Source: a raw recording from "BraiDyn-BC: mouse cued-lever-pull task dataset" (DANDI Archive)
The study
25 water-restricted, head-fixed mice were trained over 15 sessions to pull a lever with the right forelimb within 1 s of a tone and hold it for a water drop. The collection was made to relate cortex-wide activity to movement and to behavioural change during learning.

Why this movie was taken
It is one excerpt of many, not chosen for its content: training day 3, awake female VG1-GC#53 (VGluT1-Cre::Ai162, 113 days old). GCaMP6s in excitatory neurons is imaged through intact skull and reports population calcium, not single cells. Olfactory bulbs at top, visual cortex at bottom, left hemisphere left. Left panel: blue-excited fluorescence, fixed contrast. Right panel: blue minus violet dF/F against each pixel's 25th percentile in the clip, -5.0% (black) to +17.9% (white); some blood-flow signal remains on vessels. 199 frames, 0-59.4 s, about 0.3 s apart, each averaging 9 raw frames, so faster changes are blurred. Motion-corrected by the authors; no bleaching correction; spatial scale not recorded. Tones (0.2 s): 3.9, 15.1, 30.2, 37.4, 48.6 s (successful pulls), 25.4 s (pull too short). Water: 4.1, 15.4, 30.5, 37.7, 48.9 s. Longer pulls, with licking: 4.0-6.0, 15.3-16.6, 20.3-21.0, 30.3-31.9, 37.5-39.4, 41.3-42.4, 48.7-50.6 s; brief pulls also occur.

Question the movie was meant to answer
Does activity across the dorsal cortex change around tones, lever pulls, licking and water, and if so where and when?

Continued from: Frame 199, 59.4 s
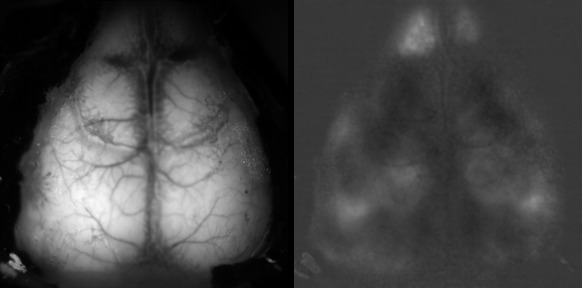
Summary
Excitatory populations across this cortex cycle between two main patterns. In one, frontal motor areas are active while paired parietal foci, probably limb and trunk cortex, fall below baseline. In the other, somatosensory-parietal areas are active and frontal cortex is low. A broad rise at the moment of action usually links them, with vessel flares showing that motion or blood signal inflates it.

The sequence ran around the rewarded pulls at 4.0, 30.3 and 37.5 s, lopsidedly at 15.3 s (only right parietal cortex low), and around brief uncued pulls with licking at 10.1 and 54.5 s. Uncued pulls at 20.3 and 41.3 s also brought broad rises, the second without a frontal phase. The fifth trial began in visual cortex (48.6 s), then passed to left limb cortex (49.5 s) and right limb cortex (51.0 s).

Parietal activity often outlasted pulls, and posterolateral bands lasted longest (12.6, 59.4 s). Parietal signal followed the body-load sensor (r about 0.7 over 2 s bins), so movement and postural feedback probably drive much of it, although the vessel signal follows the sensor as well. The frontal-raised state came while the body was still, without licks.

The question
Yes for pulls with licking, not separably for the tone. At all nine pulls with licking, cued or not, parietal cortex rose within about 1 s, and most of the cortex rose or stayed raised (4.2, 10.2, 16.2, 20.7, 30.6, 41.7, 48.9, 54.9 s); at 38.4 s mainly frontal and lateral sensorimotor cortex did. Parietal activity then often peaked after release (7.5, 17.1, 39.9, 51.0 s). Left limb cortex often leads during pulls (16.2, 31.2, 49.5 s), fitting right-forelimb use.

Frontal cortex was active before all five rewarded tones, so the cue does not start it. The 25.4 s tone with a short pull brought no broad rise, nor did the lick-free pull at 8.4 s, while the one at 44.2 s brought a weaker one. Licking may matter, but in a rest recording of this mouse, with no tones or water, lick-free pulls also came with broad rises. Pulling, licking and water overlap too closely to separate here; movement-related activity across the whole dorsal cortex is known in mice (PMC8324299). Contamination during the flares limits attribution. One early session cannot show learning.

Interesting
1. Parietal foci sink below baseline, sometimes one hemisphere first, while frontal or visual areas are active (2.7-3.6, 27.9, 34.5-37.2, 46.2-48.3 s). In these periods no pull or lick is recorded and the load sensor is mostly low, so lost movement feedback could empty the foci while frontal cortex prepares or withholds action. Local inhibition or blood absorption might also contribute. The pattern is secure, the cause is not. Imaging interneurons and thalamic axons, with face video and independent haemodynamic measurement, would test it.

2. Limb activity passes from left to right around or after release (6.0-8.4, 42.3, 49.8-51.0 s). Left-limb movement or postural correction could drive the right side; at 32.7 s the two sides equalise mostly because the left decays. Confidence is moderate, because three pulls are few. Tracking all four limbs, or training left-forelimb pulls, would test it.

3. The olfactory bulbs are often low before pulls (3.6, 15.0, 37.2, 48.3 s) and were raised 1.5-3 s after every pull with licking began, independently of cortex. Sniffing may pause or change with action, but the bulbs stayed raised through the failed trial. Confidence is low to moderate. Recording respiration during imaging, with naris occlusion, would test it.

